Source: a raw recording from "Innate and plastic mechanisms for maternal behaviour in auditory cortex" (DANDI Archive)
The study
Virgin female mice can learn to retrieve isolated pups while co-housed with a mother and litter. The authors imaged calcium in excitatory or inhibitory neurons of the auditory cortex of mothers, naive virgins and co-housed virgins during pure tones, recorded pup calls and calls morphed in tempo, to ask how much call sensitivity is innate and how experience and oxytocin shape it.

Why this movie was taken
It samples a lactating mother (M001, C57BL/6), left auditory cortex in vivo, while prototypical pup calls (most common interval between syllables; call labels 71b, j6a, 61f) were played. Sound times are not stored, so brightening cannot be assigned to a call. One grey panel shows two-photon imaging of a calcium indicator (not named) in excitatory neurons; cells brighten as calcium rises with firing. The excerpt is raw frames 629-862 of 1220, 232 frames over 59.14 s, about 0.26 s apart (3.9 Hz); 0 s is the clip start, not the recording start. Three-frame running mean (0.8 s), light smoothing, fixed contrast, gamma 0.85, 1.5-fold enlargement; no motion or bleaching correction. Scale not recorded; the view may be rotated or mirrored.

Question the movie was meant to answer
Do excitatory neurons in this mother's auditory cortex change in brightness during a period of pup-call playback, and if so which cells, when and for how long?

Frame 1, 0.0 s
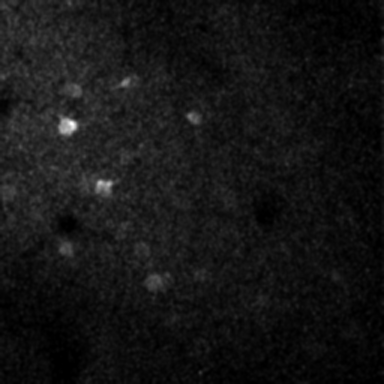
Excitatory neurons of the mother's left auditory cortex are seen here mostly at low calcium, with about ten cell bodies standing out from a faint mesh of dendrites and axons, the neuropil. Sound reaches these cells through the auditory thalamus and neighbouring cortical neurons. When a cell spikes, voltage-gated channels admit calcium, the indicator binds it and brightens, and pumps then clear the calcium, usually over about a second or more. Local inhibitory neurons, not imaged here, normally keep such responses sparse and brief. In other work, motherhood and oxytocin shift the balance of excitation and inhibition so that pup calls drive this cortex more reliably; here the test is which cells brighten during calls of prototypical tempo.

Two somata are much brighter than the rest. The second has a lobed outline and a short process, probably the base of a dendrite. One frame cannot say whether these two are firing or simply hold more indicator, or are filled with it in an unhealthy way; their later rise or fall will help decide. The dim somata are probably near rest, and silent neurons may be invisible. The round dark gaps are probably blood vessels, which contain no indicator.

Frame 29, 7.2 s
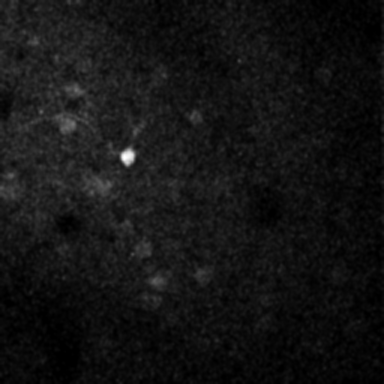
Excitatory neurons here fire one after another rather than together. The two brightest somata fade over about 5 to 7 s while keeping their places, so they were probably coming down from earlier spiking; this argues against permanently filled, unhealthy cells. A third soma, one of a close pair lying well beyond the vessel-like gap, brightens sharply by 1.3 s, stays high at 2.3 s, then dims almost to its starting level by 7.2 s. A fast rise and slow fall fits a burst of spikes followed by calcium pumping and indicator unbinding, perhaps stretched by further spikes.

By 7.2 s a fourth neuron, small and round and barely visible before, becomes the brightest cell, with a process leaving its soma, probably a dendrite also loaded with calcium. A thin arched neurite also appears across the first soma; its parent cell is unknown. Most neighbours stay dim, consistent with sparse recruitment, perhaps maintained by inhibition. Whether calls or spontaneous activity drove these cells cannot be told.

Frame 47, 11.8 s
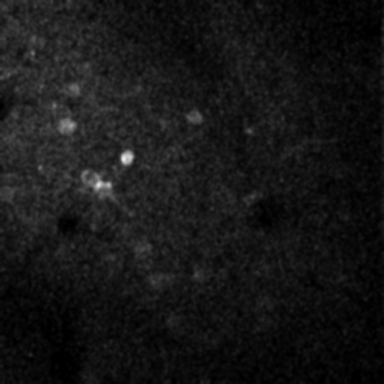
Several excitatory neurons now brighten together, so the earlier picture of cells firing strictly one after another no longer holds. The fourth neuron dims clearly until about 8.3 s, then rises again from 8.7 s to its brightest yet by 9.5 s, its dendrite visible again. The first soma and its neighbour across the dark gap follow about one frame later, from 8.9 s. Shared thalamic or local cortical input probably made all three spike, though whether a call supplied it is unknown. The pair fades over the next 2 s, while the fourth neuron stays high until about 10.5 s, which suggests more spikes or a larger calcium load to clear.

By 11.8 s a different pair lights up: the lobed soma with its process, and an adjoining cell with a bright rim and dark centre, where the nucleus probably excludes the indicator. Both were faint at 11.0 s, so this is probably a new burst, but faint neurites appear elsewhere too, so a small shift in focal plane may contribute. Most other neurons stay dim.

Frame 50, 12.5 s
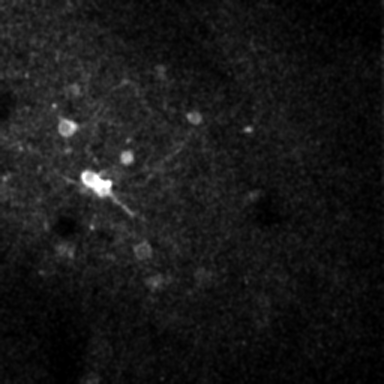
The lobed neuron and its adjoining partner have fired strongly. Both somata climb at every step from 11.8 to 12.5 s and become by far the brightest cells, which strengthens the case for a real burst over a focal shift. The frame averaging stretches any sudden onset over about 0.8 s, so the burst may have begun more abruptly. The straight process from the lobed soma brightens with it, probably because back-propagating spikes open calcium channels along a dendrite. A thin process also appears on the far side of the partner. Shared input or mutual excitation could explain the joint rise, though light spilling between touching cells may exaggerate it.

The fourth neuron, the compact round soma beside them, is still fading from its 9 s burst, so recruitment is selective. At 12.5 s the first soma brightens again, its rim and angular, pyramidal-like outline now clear. Other thin neurites and a dim ring-shaped soma sharpen in the same step, so their change may be partly a shift in focus. No call can be assigned.

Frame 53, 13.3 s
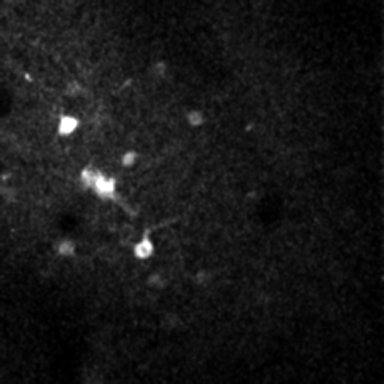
Activity now passes to other excitatory neurons as the lobed neuron's partner dims. The angular first soma brightens at every step to 13.3 s, until its rim and paler centre merge into one bright body. The dim ring-shaped soma climbs in parallel, and its process lights up from the base outward into a thin, angled stretch, probably a dendrite carrying calcium from back-propagating spikes. I earlier put this cell's change partly down to focus, but its sustained rise with a dark nucleus still visible now fits a real burst. The soma just below the vessel-like gap, nearly invisible until now, also rises steadily, though more weakly. Their matched timing suggests shared input, though a call cannot be assigned.

The lobed soma stays very bright while its partner fades, so the two are separate cells whose calcium can diverge. The tissue probably shifted: the lobed cell's process broadens and blurs, and the compact soma smears around 13.1 s. Some of the partner's fading, and the loss of distant neurites, may therefore be a change of focal plane. Most other somata remain dim, so recruitment is still sparse.

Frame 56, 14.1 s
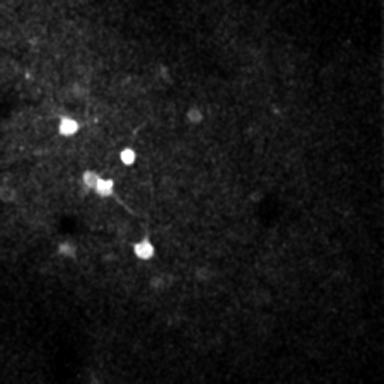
The compact round neuron, passed over when the lobed pair fired, now fires strongly again, its third burst after those at about 7 and 9 s. Its soma climbs steeply from 13.3 to 13.8 s and stays among the brightest cells at 14.1 s. A thin neurite beyond it appears at 13.6 s where its process stood at 7.2 s, so it is probably this cell's dendrite loading with calcium from back-propagating spikes. The lobed cell's process has sharpened back to the thin line seen at 12.5 s, so the tissue has probably returned near that focal plane. The compact cell was much dimmer then, which favours real spiking over refocusing.

The angular first soma and the lobed neuron stay bright, perhaps through continued spikes or slow calcium clearance, while the lobed cell's partner keeps dimming, which now looks more like true decay. The ring-shaped neuron's dark nucleus largely fills in and its angled dendrite vanishes while the soma stays bright, so that dendrite's earlier apparent outward lighting was probably partly a focus effect. Recruitment is now staggered across neighbours, but most cells remain dim.

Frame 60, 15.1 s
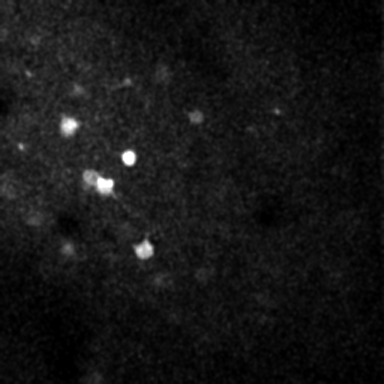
The burst is winding down unevenly, and no further excitatory neuron clearly joins it. The angular first soma and the ring-shaped neuron dim gradually together from about 14.3 s, probably because their spiking has slowed and pumps are clearing calcium faster than it enters. The compact round soma and the lobed soma stay very bright, perhaps because they are still spiking or carry a larger calcium load, although both sit at the display's ceiling, which could hide an early decline. The lobed cell's partner keeps falling steadily, so its spiking has probably stopped while the cell touching it stays active.

The compact cell's presumed dendrite fades first, by about 14.6 s, and the lobed cell's process has mostly gone by 15.1 s, while both somata remain bright. Thin dendrites generally clear calcium faster than somata because they have more membrane per volume. However, small bright points, probably neurites, and faint patches emerge elsewhere, so a slight change of focal plane probably contributes to these fades too.

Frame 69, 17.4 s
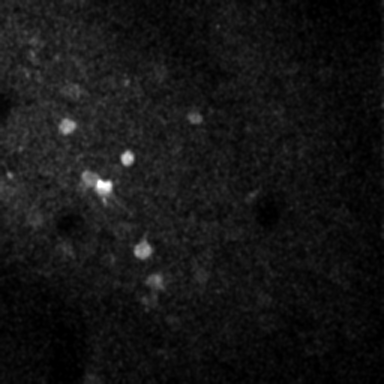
The burst keeps decaying, one neuron at a time. The compact round soma, at the display's ceiling until about 15.9 s, falls steadily to 17.4 s, so its spiking has probably slowed or stopped and calcium is being cleared. The first soma and the ring-shaped neuron have lost about half their brightness by 16.4 s; the first keeps sinking slowly, while the ring-shaped cell levels off well above rest. The lobed soma alone stays near the ceiling, more than 5 s after its rise; repeated spiking is the likeliest reason, though a large calcium load could also prolong it.

The lobed cell's straight process is still visible at 15.4 s, is lost by about 16.6 s, then faintly returns at 17.4 s beside a new short stub. The lobed soma dips and partly recovers in step with it, so either the cell fired again or a shift in focus dimmed both.

Between 16.9 and 17.4 s, the third soma, beyond the ring-shaped neuron, brightens with a patch beside it. This may be a new burst, but neurites elsewhere change in the same step, so a focal shift is equally possible.

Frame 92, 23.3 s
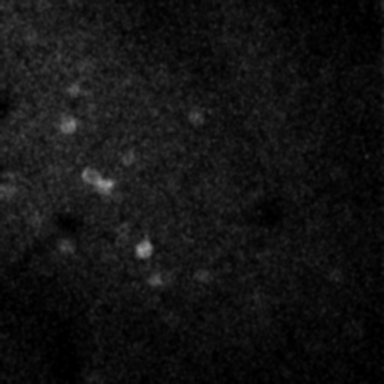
A second, smaller burst comes while the first is still decaying, in two excitatory neurons lying side by side. The third soma, which began to brighten at 17.4 s, climbs further by 18.2 s, and the ring-shaped neuron, with the short process, brightens sharply in the same step. The first and compact somata keep fading and only the lobed soma recovers slightly, so new spiking now looks likelier than the focal shift I gave equal weight; shared local or thalamic input may link the two. The third soma fades from about 18.7 s. The ring-shaped neuron dips until 19.5 s, climbs again to about 20.2 s and then declines slowly, so it probably fired a second round.

The lobed soma finally declines from about 19.5 s and by 23.3 s is nearly as dim as its partner, so its long plateau was not permanent filling. The compact soma sinks to a faint ring, its calcium probably near rest. The partner's rim sharpens at 23.3 s, perhaps only a focus change. No call can be assigned.

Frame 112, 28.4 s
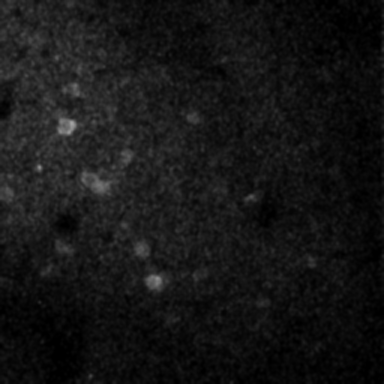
The mother's excitatory neurons now produce brief, small bursts in cells scattered across the field. The compact round soma, which I placed near rest, brightens slightly by 24.1 s, peaks around 25.1 s and then fades. The soma just below the vessel-like gap joins it by 25.1 s and is nearly back to its starting level by 27.6 s. Their overlapping rises suggest shared input, but the offset start fits loosely linked or separate spiking just as well. The compact cell's burst is much weaker and shorter than the three it fired between 7 and 16 s, probably because it fired fewer spikes.

The ring-shaped neuron, with the short process, pauses in its decline at about 23.5 to 25.4 s, then fades as pumps clear its calcium. The lobed pair dims further.

By 28.4 s the third soma, beside that declining neuron, brightens again, probably a new burst. The first soma rises too, but it has waxed and waned repeatedly, and nearby points shift, so focus may contribute. No call can be assigned.

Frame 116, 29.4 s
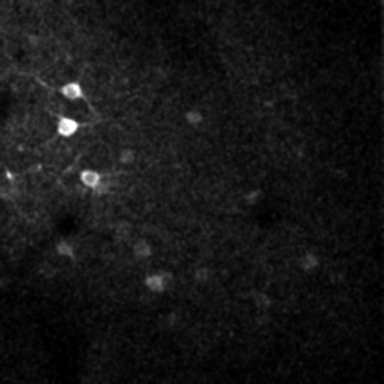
Three excitatory neurons now fire strongly within about a second, in a loose sequence. The first soma leads, climbing steadily to near its ceiling by 28.9 s. The rimmed partner of the lobed cell and a soma near the first cell start rising by 28.9 s, then brighten steeply to 29.4 s. My focal explanation for the first soma's rise at 28.4 s now looks less likely. Shared input with different thresholds, or excitation passed between these cells, could produce the stagger, though frame averaging blurs true onsets.

Processes light up with their somata: by 28.9 s on the first cell and most clearly by 29.4 s on its neighbour, probably dendrites loaded by back-propagating spikes. Their processes converge, but that does not show a synapse. The lobed cell, touching its active partner, stays dim, so recruitment remains selective. Faint haze recedes and a distant ring sharpens, so a small focus change probably adds to the neurites' clarity. No call can be assigned.

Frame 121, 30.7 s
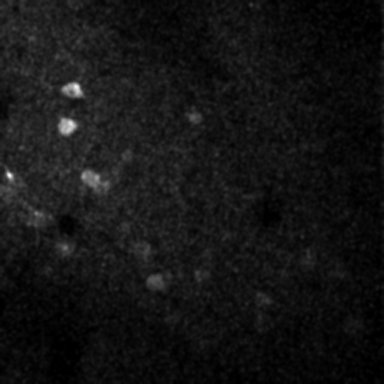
The three-neuron burst is ending, with no sign that it recruits the wider population. The rimmed partner of the lobed cell fades first, losing about half of its rise by about 30.2 s. The first soma declines more gradually from about 29.7 s, while its neighbour holds near its peak until about 30.0 s before dimming. This order probably reflects when each cell stopped spiking and how much calcium it must clear, so both upper somata are still well above rest at 30.7 s.

The first cell's processes fade almost at once, but one of its neighbour's lasts until about 30.5 s. Faster clearance in thin dendrites could explain this, but the partner's dark nucleus also fills in and distant somata weaken, so a focal shift probably contributes. A small bright point, probably a neurite, brightens by 29.7 s and persists; its parent cell is unknown. At 30.7 s a fibre and patch appear beside the vessel-like gap, either new activity or refocusing.

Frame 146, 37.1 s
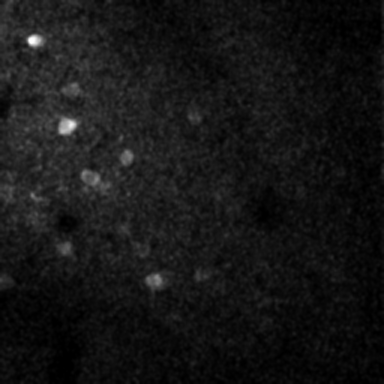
Two excitatory neurons now enter a prolonged, overlapping phase of activity. A soma beyond the two upper cells, invisible at 30.7 s and faint at 31.7 s, reaches the display's ceiling by 32.8 s and stays very bright to 37.1 s. Its abrupt rise argues against permanent filling, and because most neighbours do not brighten with it, real firing is likelier than refocusing. Repeated spikes or a large calcium load could sustain it. The first soma re-brightens from 31.7 s, peaks around 33.8 s, then declines to a lower plateau, so it probably fired again. Its neighbour sinks to a dim outline by 32.8 s, so shared input did not recruit both.

The soma below the vessel-like gap brightens by 33.8 s with short processes, then fades by 37.1 s, and the rimmed partner of the lobed cell brightens modestly with it, peaking near 34.3 s. The third soma dims until about 34.5 s and rises again from about 36 s, and the compact round soma joins at 37.1 s, while the ring-shaped neuron stays near rest. These staggered rises suggest partly independent drive. No call can be assigned.

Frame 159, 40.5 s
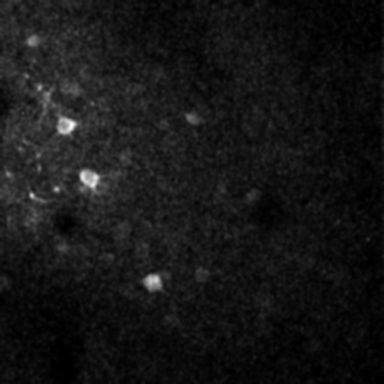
Three excitatory neurons now fire in a new staggered burst as the earlier prolonged activity ends. The third soma dims until about 38.7 s, then rises through 39.9 s. The rimmed member of the lobed pair, faint at 39.4 s, brightens abruptly by 39.9 s with a process below it, and the first soma jumps only at 40.5 s. Shared input with different thresholds, or relayed excitation, could produce this order.

A beaded neurite network sharpens near the first soma at 40.5 s, and a short curved neurite near the vessel-like gap, already faintly visible at 37.1 s, brightens again. Some are probably calcium-loaded dendrites, though crisper dark nuclei suggest that a focal shift adds clarity.

The soma beyond the upper cells loses most of its brightness between 37.6 and 39.4 s, so its sustained spiking has probably stopped. The compact soma's small rise was brief; it sinks nearly to background. A distant soma brightens modestly from 38.9 s, while most others stay dim. No call can be assigned.

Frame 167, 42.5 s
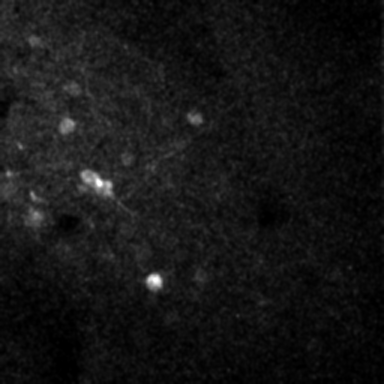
The lobed excitatory neuron fires again, about 2.5 s after its touching partner. It is indistinct through 41.7 s, emerges by 42.2 s and brightens sharply by 42.5 s, with its straight process visible again, probably a dendrite loaded by back-propagating spikes. The pair rose together at 11.8 s, but the partner fired alone near 29 s, so their coupling is loose and shared input need not bring both to threshold. The brightest spot lies where they meet, so overlapping light probably exaggerates it.

The partner and the first soma are past their peaks; the first soma falls steadily from about 40.9 s as calcium clears. Its nearby beaded neurites are mostly gone by 41.2 s, through faster clearance or a focal shift. The third soma dips slightly by 41.0 s, then climbs to near the ceiling by about 42 s, so it probably fired a second round. A patch beside the vessel-like gap brightens by 41.7 s and persists. Long faint fibres also appear at 42.5 s, perhaps partly through refocusing. No call can be assigned.

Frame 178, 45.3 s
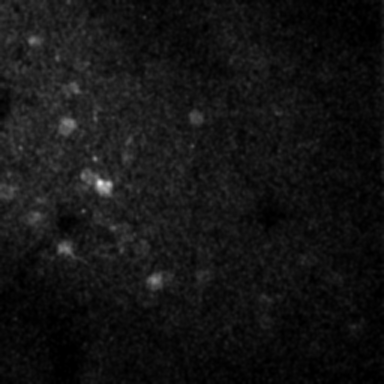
The lobed neuron completes a shorter burst, and a different excitatory neuron then becomes active. The lobed soma reaches the display's ceiling by 43.0 s while its partner keeps fading. The bright spot I put down to overlapping light remains as one of its lobes, so it probably belonged largely to this cell. The soma falls from about 43.3 s, holds level around 44 s and falls again from about 44.6 s, far sooner than in its first burst, which favours repeated spiking over slow clearance as the cause of that earlier plateau.

Its dendrite-like process is brightest at 43.0 s, has lost about half its brightness by 44.0 s and is nearly gone by 45.3 s, while the soma is still well above rest; this fits faster calcium clearance in a thin dendrite. The third soma declines throughout, so its spiking has probably slowed or stopped.

The soma below the vessel-like gap, faint at 44.8 s, brightens with a thin process by 45.3 s, probably a new burst. Scattered points and neurites appear in the same step, so refocusing may add to it. No call can be assigned.

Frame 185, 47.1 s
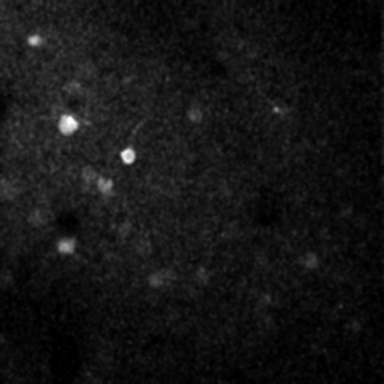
A new staggered burst recruits three excitatory neurons while the lobed cell's calcium keeps falling. The first soma begins to rise by 45.8 s, as a rim around a darker nucleus, then climbs steeply to the ceiling by 46.6 s and stays there. The soma beyond the upper cells, active for several seconds from 32 s, rises almost in step but is already dimming by 47.1 s, so it probably fired fewer spikes. The compact round neuron lags: it is faint at 46.6 s, then brightens sharply to 47.1 s around a dark nucleus. Shared input with different thresholds, or excitation relayed between cells, could produce this order.

Tissue detail changes around 46.6 s: a dark gap, probably a vessel, emerges above the first soma, and the process of the soma below the other gap disappears. Focus probably shifted, but the first soma was rising before this, and the compact cell climbs afterwards amid steady surroundings, so both probably fired. The thin, angled process near the compact cell stands where its process appeared at 7.2 and 13.6 s, so it is probably its dendrite. The third soma also dims. No call can be assigned.

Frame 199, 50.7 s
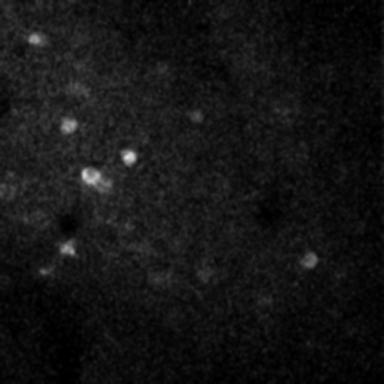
Activity passes from the compact round neuron to the lobed neuron's rimmed partner, again without the lobed neuron joining in. The compact soma reaches the display's ceiling by 47.6 s, when its angled process visibly meets the soma, so this is probably its dendrite, as I suggested. The process is nearly gone by 48.4 s while the soma stays saturated until about 49.4 s. Faster clearance in a thin dendrite fits, though a focus change could contribute. The soma then falls through 50.7 s, so its spiking has probably slowed.

The rimmed partner brightens modestly by 48.4 s, then climbs more clearly from 50.2 to 50.7 s around a dark nucleus, probably a new burst; the lobed soma dims slightly beside it. A distant soma also rises by 48.4 s and stays up, suggesting sparse, scattered drive. The first soma keeps fading as calcium clears, whereas the soma below the vessel-like gap changes little. A small patch beyond that soma emerges by 50.7 s, perhaps a neurite or refocusing. No call can be assigned.

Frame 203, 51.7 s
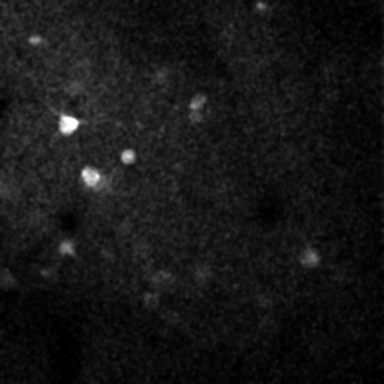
The first soma fires again before its calcium from the 46 s burst has fully cleared. It changes little to 50.9 s, brightens by 51.2 s, then climbs steeply to the ceiling by 51.7 s. Thin processes emerge from opposite sides of its angular body at 51.7 s, probably dendrites loaded by back-propagating spikes. Its rise far exceeds any change in the somata nearest it, so new spiking is likelier than refocusing.

The lobed cell's rimmed partner keeps brightening slowly, and its dark nucleus partly fills in from 51.2 s. Calcium may be spreading through the cell, though the distant soma blurs over the same interval, so a focal shift probably contributes. The compact round neuron holds nearly steady, its fall having slowed.

A soma emerges beside a dim distant cell by 51.5 s, and another at the field's edge. Both rise in step with the first soma while the dim cell next to one of them hardly changes, so weak co-activation is plausible, though cells coming into focus remain possible. No call can be assigned.

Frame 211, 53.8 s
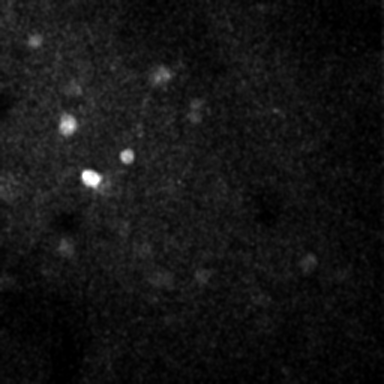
The lobed cell's rimmed partner fires a second, stronger round as the first soma's burst ends. The partner holds a moderate level until about 52.2 s, brightens by 52.5 s while its rim is still visible, and saturates by 52.7 s, staying there to 53.8 s. A step on top of already raised calcium probably reflects added or faster spiking. The adjoining lobed soma remains a dim patch, so the drive again separates the two cells.

The first soma stays at the ceiling until about 53.0 s, then fades enough for internal structure to reappear, as calcium clears. Its processes are mostly gone by 52.5 s, through faster clearance or a small shift in focus. The compact round neuron dims to about 53.0 s and then rises again to 53.8 s, a small new burst.

A dim soma beyond these cells brightens gradually to about 53.2 s and holds, while a thin fibre on its near side appears and weakens by 53.8 s, though no join is visible. In this mother's tone recording the matching soma and fibre also light together, so the fibre is probably its dendrite. The distant pair and the edge soma dim over the same seconds, so refocusing may explain part of this. No call can be assigned.

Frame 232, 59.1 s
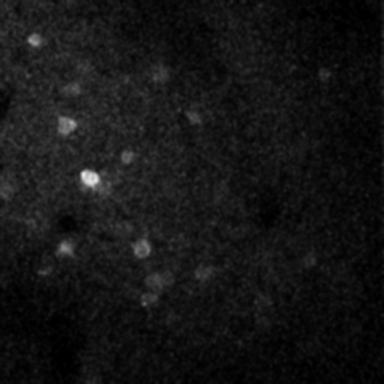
The rimmed partner of the lobed cell fires a third round within about 8 s, so its drive comes in repeated bouts. Its soma dims from 53.8 to 55.6 s, then returns to the ceiling by 56.3 s as several thin processes fan out from it, probably basal dendrites loaded by back-propagating spikes. They are gone by 57.3 s while the soma is still saturated. Faster clearance in thin dendrites fits, though the soma below the vessel-like gap, which re-brightens from about 54.5 s, shows and loses its processes at the same time, so focus may contribute. The partner's soma then fades until internal structure reappears, and the lobed cell stays dim.

The compact neuron's small burst peaks at about 54.0 s and then fades. The first soma fades until 58.4 s, then rises modestly at 59.1 s. The ring-shaped neuron that fired at 13 and 18 s, near rest since about 30 s, brightens again by 58.4 s and persists, probably a new burst, though faint cells sharpening below it suggest some refocusing.

Over this minute, scattered excitatory neurons fired in repeated bursts, with calcium raised for about one to several seconds; without sound times, their link to pup calls remains untested.

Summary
Excitatory neurons in this mother's auditory cortex receive sound through the thalamus and neighbouring cells. Spikes admit calcium, which brightens the indicator until pumps clear it. Local inhibition, not imaged here, probably helps keep activity sparse.

Throughout the minute, small changing groups fired while most visible cells stayed dim. Early bursts came in the third soma, then the compact round cell at 7 s, and at 9 s the compact cell with the first soma and its neighbour. The touching lobed and rimmed cells fired from 11.8 s. The angular first soma and a ring-shaped cell followed to 13.3 s, and the compact cell again by 14.1 s. This largest episode decayed unevenly, with the lobed cell bright until about 19.5 s and the ring-shaped and third cells firing at 18 s.

Later bursts came near 25, 29, 33, 40, 43 and 46–47 s. The first, rimmed, lobed, compact and third cells all recurred, and the rimmed cell dominated from 52 to 59 s. Several cells faded back towards rest and fired again, which argues against permanent filling. Some thin processes came and went partly through focal shifts.

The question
Partly. Excitatory neurons clearly changed brightness: at least ten distinguishable somata rose and fell. The first soma peaked near 9.5, 13.8, 29.7, 34, 40.7, 46.8 and 52.5 s; the rimmed cell near 12.5, 29.4, 40.5, 53 and 56–58 s; the lobed cell near 12–19.5 and 42.5–44.5 s; the compact cell near 7, 9–10.5, 14–16 and 47–49.5 s, and weakly near 25, 37 and 54 s; the third soma near 2, 18, 28.5 and 40–43 s; the ring-shaped cell near 13–15 and 18–20 s. Raised calcium lasted about one to eight seconds.

Display saturation hides true peaks, frame averaging blurs onsets, and focal shifts make faint rises uncertain. In a recording of this mother during pure tones, in what is evidently the same field, the first, rimmed, lobed, compact and ring-shaped cells also fired in scattered bouts, so such bouts are not specific to call playback; the third soma stayed dim there. Without sound times or a silent comparison, the movie cannot show whether calls drove any burst.

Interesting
1. The touching lobed and rimmed cells rose together at 11.8 s, but the rimmed cell fired without the lobed one near 29 and 50–58 s, and led it by about 2.5 s at 40 s. They may share some inputs yet differ in tuning or threshold. Their independence is fairly certain, its cause is not. Signal demixing with repeated, timed calls would test it.

2. The lobed cell stayed near the ceiling for about 7 s in its first burst, with a dip near 16.6 s, but only about 1–2 s in its second. Sustained spiking, perhaps a changing network state, is likelier than slow calcium clearance. Confidence is moderate, because the dip could be a second round of spikes or a focal shift; simultaneous electrical recording and unsaturated traces would decide.

3. Processes often faded before their somata, as at 43.0–45.3, 47.6–48.4 and 56.3–57.3 s. This could show faster calcium clearance in thin dendrites after back-propagating spikes. Confidence is low to moderate, because focus moved at times. Fast volumetric imaging with a calcium-insensitive structural marker would separate these explanations.

